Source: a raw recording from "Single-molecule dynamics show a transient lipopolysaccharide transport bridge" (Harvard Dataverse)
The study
The authors label one subunit of the LPS transport machine (LptA, B, C, D or E) in bacteria, inferred to be live Escherichia coli, and record single molecules by TIRF, which lights only the side of each cell next to the coverslip. These proteins carry LPS from the inner to the outer membrane.

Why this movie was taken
It is one of many raw recordings in a dose series (arabinose labels 0, 1, 5, 15, 30; concentrations unknown) for tracking labelled LptC, the inner-membrane-anchored subunit, in cells with arabinose-inducible LptC(G153R), a mutant with disrupted LptA binding. This one is dose 1. Yellow to white: labelled LptC (dye unknown). Blue: cell bodies from one inverted phase-contrast still taken about 24 s earlier, repeated in every frame and possibly offset. No stimulus during filming. 150 frames, 0.10 s apart, 0 to 15.2 s, from a 51 s recording; spot-rich 30.7 µm crop, 0.080 µm per pixel, smoothed, background-subtracted, fixed contrast, no bleach or drift correction. Brightness and spot counts are not comparable between movies. Spots may bleach, blink or leave the lit zone; some may be dye on the glass.

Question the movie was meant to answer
How do labelled LptC molecules move, and does this depend on the amount of LptC(G153R) induced?

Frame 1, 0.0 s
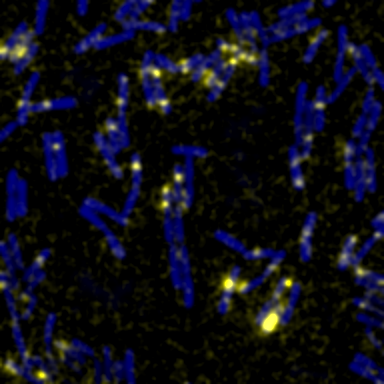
Each of these rod-shaped bacteria, probably E. coli, must carry newly made LPS across its periplasm to the outer membrane. In the established model, LptB2FG uses ATP to extract LPS from the inner membrane and push it through LptC, then along a bridge of LptA to LptDE, which inserts it at the surface. LptC is held in the inner membrane by a single helix, so its motion should report its partners: LptC outside a bridge should diffuse within the membrane, while LptC joined through LptA to the slow-moving outer-membrane LptDE should be nearly stationary. LptC(G153R) binds LptA poorly and may compete with normal LptC for LptB2FG; low induction here may leave many bridges intact, though the mutant's level is not shown.

At the start, labelled LptC appears as separate spots on many cells, along their sides and near their ends, while other cells show almost none, consistent with sparse or uneven labelling. Compact spots fit molecules that move little during an exposure, but one frame cannot separate bridged from diffusing LptC. The intense patch at one cell's end is far brighter than most spots, so it probably holds many fluorophores, perhaps clustered protein, a damaged cell or stuck dye. Spots just outside cell outlines may reflect offset of the earlier cell image or dye on glass.

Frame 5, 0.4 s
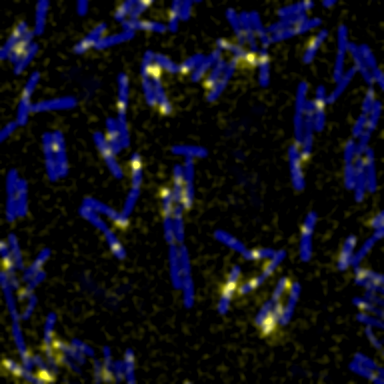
LptC now seems to show two kinds of motion, slow and fast, within 0.4 s. Some molecules hardly leave their place: the spot near the tip of the curved cell and the one in the isolated side-by-side pair stay put within roughly a spot's width. The curved-cell spot dims around 0.2 s and recovers at the same site, so the dye may have blinked or blurred. Such immobility fits LptC tied through LptA to LptDE, though glass-bound dye would also stay still.

Elsewhere, signal shifts or smears along cells between frames. In one cell of the upper group, a spot appears near the free end, then signal is again farther from it, as expected for inner-membrane diffusion of LptC lacking a bridge; crowding prevents certain identification of the same molecule.

The intense polar patch stretches along its cell, then becomes dimmer, making a single stuck dye aggregate less likely. It probably contains several mobile molecules, with bleaching or dispersal lowering its signal.

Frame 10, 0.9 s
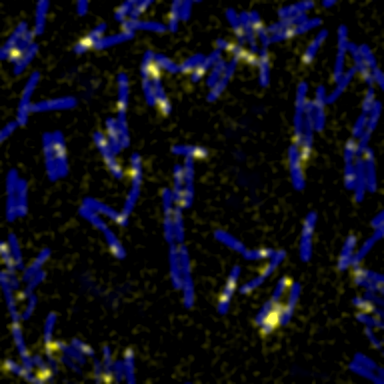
LptC is sampling the inner membrane while other molecules stay put. In the curved cell, the tip spot dims while a second, brighter spot stands about 0.9 µm farther along at 0.8–0.9 s. Both are visible together, so these are at least two molecules and the tip one need not have jumped. The side-by-side pair's spot also broadens and moves slightly, so its anchoring is less certain.

Better candidates for LptC bound through LptA to LptDE are spots that hold: one partway along the upright cell since 0.4 s, and one near an end of the bent cell, whose sharp bend suggests two rods meeting tip to tip. The brightest steady spot lies opposite the polar patch, but at the edge of a thinner rod's tip. A narrow neck joins that rod to the patch's short cell, so the two probably sit in separate compartments; dye on glass remains possible. In the long paired cells, a spot holds its place from about 0.5 to 0.8 s, then disappears by 0.9 s, through bleaching, blinking or rapid release.

The polar patch spreads, then becomes compact and bright again, favouring several mobile molecules over irreversible bleaching as the cause of its earlier dimming.

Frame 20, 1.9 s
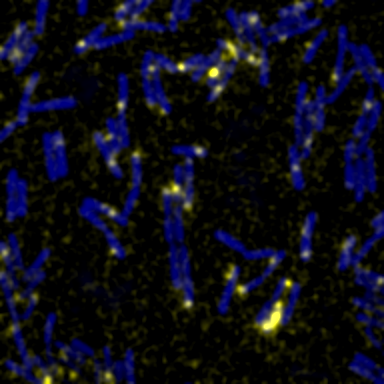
Over this second LptC sorts more clearly into held and mobile molecules, as expected if only some are tied through LptA to LptDE. On the upright cell near the centre, one spot keeps its place to within about 0.1 µm throughout, and the spot opposite the polar patch also stays put. Holding still this long favours a bridge-like anchor, but glass-bound dye would look the same.

In the curved cell, the farther spot is gone by 1.0 s, while the spot nearer the tip lingers and then creeps roughly 0.6 µm to the tip between about 1.4 and 1.7 s, where it rests. Such slow, interrupted travel is what LptC diffusing in the inner membrane and pausing at a pole would show, so its early stillness was probably not a firm bridge.

In the upper group, a spot appears by 1.4 s and remains in place to 1.9 s, becoming brighter. It could be LptC newly captured by a bridge, but a dye switching on or a second molecule overlapping it is equally possible. The polar patch keeps changing shape and briefly becomes lobed, supporting several molecules.

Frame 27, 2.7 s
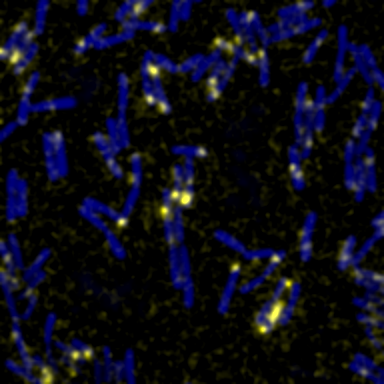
LptC holds end here as well as persist, which fits temporary capture alongside free diffusion. The clearest is on the upright cell: its spot, steady to within 0.1 µm since 0.4 s, is lost in a single step by 2.4 s. At the far end of the long paired cells, a spot seen only briefly is gone by 2.2 s, and the end spot on the bent cell fades from 2.1 s and is gone by 2.3 s. These losses could be release from LptA, but bleaching or blinking would look the same. The spot opposite the polar patch still holds, as a long-lived bridge or stuck dye would.

In the bent cell's other arm, LptC instead travels about 1 µm toward that arm's far end between 2.0 and 2.7 s, in small successive steps, as one molecule diffusing in the inner membrane would.

The polar patch separates into about three spots at 2.4–2.6 s, and by 2.7 s the inner ones have merged into a streak along the cell. This is the clearest evidence yet that it contains several LptC molecules or small clusters, at least some mobile.

The upper group's brightening spot does not last: signal shifts and breaks up, which weakens the earlier idea of stable capture there.

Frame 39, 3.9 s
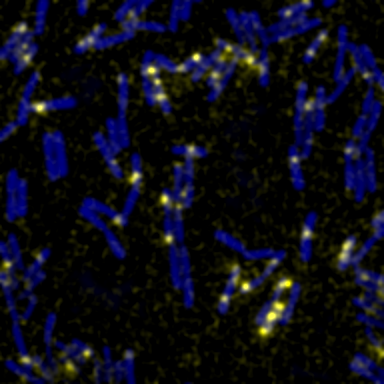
LptC here wanders and pauses within the same short stretch of time, as expected if inner-membrane diffusion is broken by brief holds. In the short cell lying across the tips of the central group, signal leaves one end and brightens near mid-cell at 3.0 s, then resolves into two spots almost 1 µm apart at 3.2 s. At least two molecules are therefore present. The one farther from the starting end shifts about 0.6 µm back and settles near mid-cell by 3.7 s, holding to 3.9 s.

By contrast, the bright spot in the paired cells above keeps its place for all 1.2 s despite dimming at 3.5 s, making it a new candidate for bridged LptC, with stuck dye still possible. In a nearly unlabelled side branch, a spot appears at 3.5 s through arrival in the lit zone or dye recovery, then drifts about 0.6 µm toward the branch's base by 3.9 s, so it is mobile rather than captured.

The polar-patch cell ends with several separate spots, again showing multiple labels. The opposite spot stays in place, although fainter signal spreads from it along its own rod after 3.5 s, so a second molecule may be passing.

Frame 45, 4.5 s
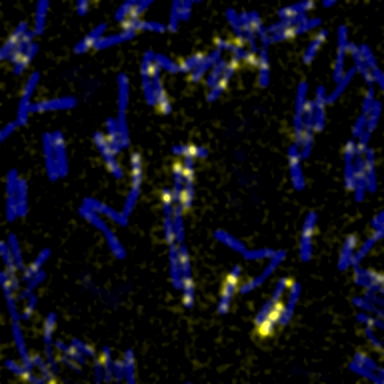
LptC lights up together at several places in one nearly dark cell here, a change too coordinated for separate captures. In the far cell of the long central group, signals appear at mid-cell and near the far end at 4.0 s. The far-end signal peaks near 4.2 s and resolves into two spots over 1 µm apart, so at least three labels are present and the brightening was overlap. The mid-cell spot moves about 0.8 µm away from the far end by 4.5 s, as mobile LptC would. The cell tilting into the lit zone could reveal several molecules at once, although chance arrivals remain possible.

In the side branch, LptC keeps wandering: the spot stretches along the cell at 4.0–4.1 s, fades through 4.3 s and is nearly lost by 4.5 s. A mobile molecule blinking or leaving the lit zone fits better than bleaching at a fixed site.

In the neighbouring long cell, a side spot keeps its position from 3.8 to 4.4 s and then halves in brightness, so bleaching, blinking or release all remain possible. The spot opposite the polar patch is compact again and still in place, favouring a passing neighbour; it remains a candidate for a bridge or stuck dye.

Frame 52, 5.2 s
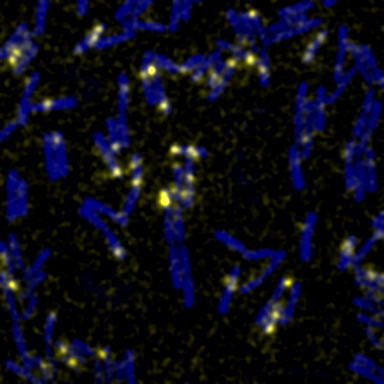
LptC positions turn over quickly here, as expected for inner-membrane diffusion with short holds. The far cell of the long central group loses all its labelled LptC within about half a second: its far-end signal is gone by 5.0 s and its mid-cell spot by 5.1 s. Because these spots also appeared together, the cell leaving the lit zone explains the loss better than separate bleaching or release.

In the short crosswise cell, one spot stays near mid-cell while a second moves about 0.6 µm outward to the tip between 4.8 and 5.2 s, so both behaviours occur in one cell. In the side branch, faint signal moves about 0.6 µm outward from 4.6 s, then stops and brightens from 4.9 to 5.2 s, as a diffusing molecule that pauses would. A new spot also appears at one end of the bent cell by 4.8 s and stays near it.

At the tip of the other long cell, a bright spot holds to within about 0.1 µm throughout and elongates at 5.2 s, probably because a second molecule overlaps it. The polar patch loses about half its signal between 4.7 and 5.2 s, through dispersal out of the lit zone, blinking or bleaching. The opposite spot still holds, remaining a bridge or stuck-dye candidate.

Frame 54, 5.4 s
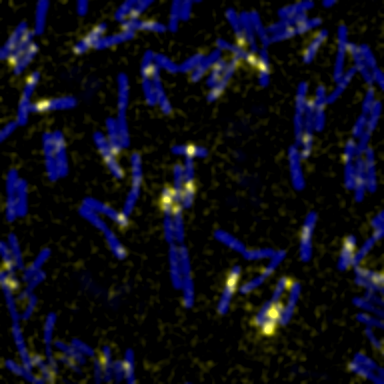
LptC molecules that shared one site now separate, as expected for independent diffusion in the inner membrane. At the tip of the long central cell, the bright signal is compact again at 5.3 s, then dims as several spots resolve within about a micrometre at 5.4 s. This supports the earlier overlap reading and weakens any single-bridge interpretation, though molecules in neighbouring cells may contribute.

In the short cell across the central group's tips, one of two spots is lost by 5.3 s while the other sharpens and stays put. A faint, broad signal in the small rod beside the polar-patch cell likewise becomes one bright spot that holds its place to 5.4 s. Both fit slowing or brief capture, but overlap or dye recovery could also brighten them.

The side-branch spot elongates along its cell, so its hold looks less secure. The spot opposite the polar patch still keeps its place.

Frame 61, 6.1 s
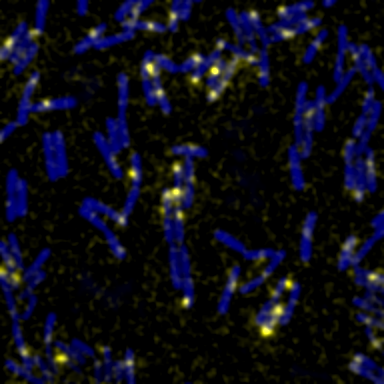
LptC in the short crosswise cell dims here without clearly leaving. Its mid-cell spot keeps its place to 5.9 s, weakens at 6.0 s and is faint at 6.1 s, but the remaining signal still lies at the same site. That fits a held molecule whose dye is blinking, or one briefly out of the lit zone, better than release from LptA, after which LptC should spread along the membrane.

In the small rod beside the polar-patch cell, signal moves toward one tip, resolves into two spots about 1 µm apart at 6.0 s, then collapses to a faint streak. This corrects the earlier reading of brief capture there: at least two molecules probably overlapped.

The side-branch spot wanders by about half a micrometre, nearly vanishes at 5.9 s and is visible nearby again by 6.1 s, so its dye may have blinked, though another LptC could have arrived. The spot opposite the polar patch still holds, while a single bright spot appears at the long central cells' far end only by 6.1 s, in a cell that had been almost empty since about 5.1 s.

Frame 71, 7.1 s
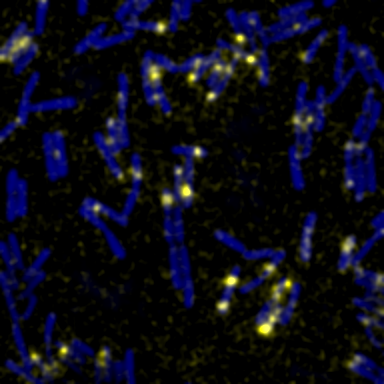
LptC diffusion is easiest to follow here in cells holding little label. On the upright cell, one spot leaves the tip and travels about 1 µm along the cell between 6.4 and 7.1 s, as a molecule free in the inner membrane would. On the bent cell's upper arm, another stays close to the inner end of the arm, moving only a few tenths of a micrometre.

In the short crosswise cell, signal is back at mid-cell by 6.3 s and shifts about half a micrometre by 7.1 s, so this LptC is slow but not fixed. The side-branch spot moves to the branch's base by 6.3–6.4 s, returns about half a micrometre outward, then disappears after 6.7 s, which argues against a firm bridge there.

In the long central cells, the far-end spot holds and dims until 6.6 s. A second spot more than 2 µm away is already visible then and moves farther off by 6.9 s, so these are different molecules.

The small rod resolves into two compact spots a little over 2 µm apart, one having moved about 0.7 µm toward the far tip, confirming multiple labels. The polar patch dims at 6.3 s and rebounds by 6.9 s, as LptC molecules disperse and regather or their dyes blink, while the opposite spot persists.

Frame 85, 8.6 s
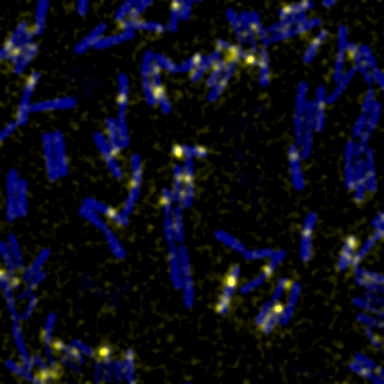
LptC holds and free diffusion still coexist, and one apparent hold proves to be mobile LptC lingering at an occupied site. In the paired cells beneath the short crosswise cell, signal stays bright near one site until 7.8 s, then weaker spots appear along the cells from 8.1 s. A dimmer spot remains at the original site throughout, in the gap between the two cells, so overlapping molecules separated and at least one stayed; that one may be bridged or stuck to glass.

The bent cell's upper arm gives a clearer case of mobility: its spot pauses to 7.5 s, then moves about 1.4 µm toward the arm's far end by 8.5 s, as one molecule diffusing in the inner membrane would.

The spot at the long cell's tip keeps its place despite brightness swings, as does one in the crowded upper group. Both fit LptC tethered through LptA, but pole-confined molecules or glass-bound dye remain possible. The short crosswise cell resolves into two spots almost 2 µm apart by 8.4–8.6 s, so the earlier single slow, blinking LptC reading is less secure.

The polar-patch cell's signal fluctuates while spots also appear along the thinner rod beyond it. The opposite spot stays put but drops to roughly two-thirds of its brightness after about 8.4 s.

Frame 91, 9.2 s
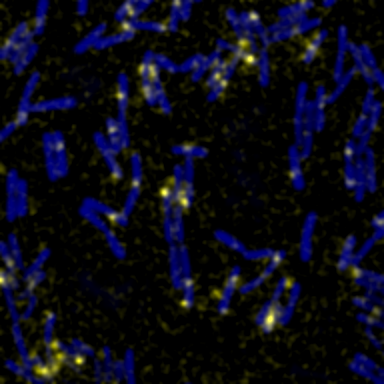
LptC gives up another end-of-cell stop here, and this time the loss looks like movement. In the short crosswise cell, the brighter of its two spots holds at one tip to 9.0 s, broadens at 9.1 s, and by 9.2 s leaves only weak signal nearer mid-cell. Release into the inner membrane fits, though bleaching could unmask a dimmer molecule. Its partner at the other tip had faded by 8.9 s. On the upright cell, one spot moves about 0.7 µm inward by 8.8 s and then returns by 9.2 s, a back-and-forth path that diffusion in the membrane readily explains.

The upper group's held spot spreads and dims at 9.0–9.1 s, then reappears at nearly the same site, favouring blinking or a brief excursion over permanent release. A neighbouring compact spot peaks at 9.0 s and breaks into weaker ones, as overlapping molecules would.

The long cell's tip spot stretches and ends roughly half a micrometre away, weakening its bridge reading. Polar-patch signal smears, then compacts, as mobile LptC would. The opposite spot keeps its place but stays dimmer than before, so its earlier dimming was not departure, though part of its label may have bleached.

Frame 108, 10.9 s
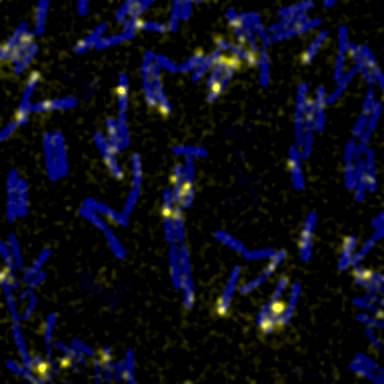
LptC stops and starts again on the upright cell, the most readable change of state so far because few molecules crowd it. A spot that had been drifting settles within about 0.1 µm from 9.4 to 10.5 s, vanishes at 10.6 s and reappears at 10.7 s, ending about 0.4 µm nearer the tip by 10.9 s. A brief LptA-linked hold followed by renewed diffusion fits, though the one-frame gap means a second molecule could have replaced the first.

The spot opposite the polar patch, in place since the start, fades further and is lost at 10.6–10.7 s without moving. Bleaching or release after more than 10 s could do this; so long a stop is unlike the others here and may be stuck dye.

In the short crosswise cell, the tip flickers, bright at 9.5, 10.2 and 10.6 s and nearly empty between, through blinking or repeated pole visits. The release suggested at 9.2 s is therefore less secure.

In the bent cell, a spot strengthens at 10.0–10.3 s and resolves into two at 10.6 s, as overlapping mobile molecules would. The polar patch's brightest signal shifts more than 1 µm from the pole, again suggesting mobile LptC, and a spot returns in the nearly unlabelled side branch at 10.8 s.

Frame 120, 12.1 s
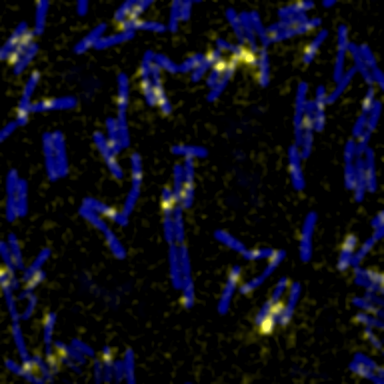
LptC gives a clear contrast between a held and a drifting molecule. On the side branch, a spot stays within about its own width from 10.9 to 12.1 s, steadiest after 11.3 s, as expected for LptC bridged through LptA, though stuck dye would match. On the upright cell, the spot fades, shifts about half a micrometre toward the tip by 11.5 s, then lies over 1 µm back along the cell by 12.1 s. If this is one molecule, whatever held it earlier has let go and it is diffusing again; glass-bound dye could not do this.

Pole visits remain short: the crosswise cell's spot appears by 11.5 s, peaks at 11.6–11.7 s, moves about 0.4 µm inward as it fades and is gone by 12.1 s. In the small rod, signal seems to switch ends between 11.5 and 11.6 s, but spots at both ends are visible together from 11.2 to 11.5 s, so these are different molecules rather than one implausibly fast jump.

In the paired cells of the upper group, a flare near the free ends at 11.5 s gives way to several spots, favouring transient overlap of mobile LptC. The site opposite the polar patch shows only weak signal.

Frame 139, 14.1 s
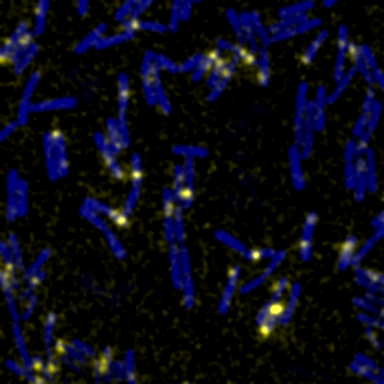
LptC leaves a stop by visibly moving away, the clearest release in the movie so far because the cell is almost empty. On the side branch, a spot fixed to within about 0.1 µm since 11.3 s begins to shift at 13.1 s, travels about 1 µm toward the branch's free end by 13.6 s, and is gone by 13.8 s. Bleaching cannot move a spot, and glass-bound dye would not follow the cell, so a molecule detaching from an anchor such as LptA fits best, although a second molecule replacing the first is not excluded.

In the curved cell, by contrast, signal stays within about a spot's width from 12.1 to 14.1 s, brightest at the end. LptC joined through LptA to LptDE would sit this still, but glass-bound dye would too, and the late brightening could be a second molecule.

In the polar-patch cell, the strongest signal shifts about 1.5–2 µm inward from the pole, leaving a weaker polar spot, as expected for several mobile LptC molecules. The upper central cells also redistribute, through overlap or bleaching.

An isolated rod, labelled earlier but dark since about 11.4 s, has signal again from 13.1 s and two spots by 14.1 s, so apparently empty cells can contain LptC outside the lit zone or blinked off.

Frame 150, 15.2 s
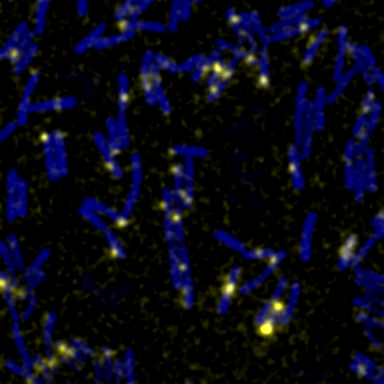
LptC in the curved cell ends its stop here, so that hold lasted at least two seconds rather than being permanent. The spot shifts about 0.3 µm toward the nearer tip from 14.1 to 14.3 s, then dims sharply by 14.5 s, leaving faint signal until 14.7 s. Movement before loss leans toward release from LptA into the inner membrane over bleaching in place, but the shift is small and a neighbouring molecule could cause it.

In the upper central cells, the compact spot resolves into two by 14.3 s, so overlap explains it. Nearby, another LptC appears by 14.7 s and stays put to 15.2 s, a new but short bridge candidate. The dim spot in the gap between the two upper central cells remains to the end, a persistence that suits stuck dye as well as a bridge.

The small rod's two separate signals approach one another and become one mid-cell spot, as mobile molecules meeting would. The polar-patch cell regains its strongest signal at the pole, while the isolated rod goes dark again.

Overall, this movie supports mobile and briefly held LptC at low induction; the effect of LptC(G153R) requires comparing tracks across doses.

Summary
In the established model, LptB2FG extracts LPS from the inner membrane using ATP and passes it through LptC, then across an LptA bridge to LptDE in the outer membrane. LptC should therefore diffuse when unbridged and stay nearly still when joined to LptDE; another inner-membrane protein, TolA, is known to slow this way when coupled to outer-membrane proteins (PMC5852019). Labelled LptC showed both behaviours throughout. Spots travelled about 1–1.4 µm along thinly labelled cells within about a second: the bent cell's arm at 2.0–2.7 and 7.5–8.5 s, and the upright cell at 6.4–7.1 and 11.5–12.1 s. Others stopped for one to a few seconds: the upright cell at 0.4–2.3 and 9.4–10.5 s, the side branch at 11.3–13.0 s and the curved cell at 12.1–14.1 s. The polar patch repeatedly split and regathered within one short cell, so it contains several labels, some mobile. Several apparent captures and jumps proved to be two molecules, and some releases may have been blinks. The signal on the cells fell only about a fifth in 15 s.

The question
The movie answers this partly. LptC appears to mix inner-membrane diffusion with holds lasting from tenths of a second to a few seconds. The best single sequence is the side branch: a spot fixed to within about 0.1 µm from 11.3 s moves off about 1 µm between 13.1 and 13.6 s, as release from an anchor would look. The upright cell's stop and restart (9.4–12.1 s) supports it. Because overall signal loss is slow, bleaching alone probably explains few of the two-second holds, but blinking, exit from the lit zone and crowding remain alternatives. Three spots are outliers, nearly fixed for 10–15 s: opposite the polar patch (0–10.5 s), in the upper group, and between two upper central cells. They may be bridges, but also dye stuck beside cells. One uninduced field also held one such spot for 15 s, and another field at this dose had none. Bare glass here carries almost no spots, so stuck dye is unlikely to explain most brief holds. Dependence on LptC(G153R) is not answered: this is one dose, with no measured mutant level. That needs many tracks, bleaching-corrected hold times and all doses.

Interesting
1. LptC signal recurs where the bent and curved cells' ends meet (2.7, 5.4 and 15.2 s). A spot travels to this end at 2.0–2.7 s, which favours repeated visits to a confining pole, but a favoured bridge site or some glass-bound dye is not excluded. Confidence is low, since two cells meet there. Longer tracking with labelled LptD, simulations of diffusion in rod-shaped cells, and dye-only controls could separate these.

2. The polar-patch cell carries far more signal than its neighbours. Over time its LptC covers the whole length of one short cell, about 2.7 µm, and stops at the neck joining it to a thinner rod. The label is therefore confined by the cell, not gathered at one pole. This cell may overexpress or be overlabelled, or may be damaged. I am fairly sure there are multiple labels, but unsure why. Viability staining, total-LptC imaging and photobleaching recovery across the neck would test this.

3. One side-by-side pair shows no clear LptC spot at any time, while nearby cells show spots. Labelling or expression may vary between cells; transport activity need not. I am moderately confident in the difference, not its cause. Whole-cell counting with a second LptC tag, plus a per-cell reporter of arabinose induction, could distinguish these.

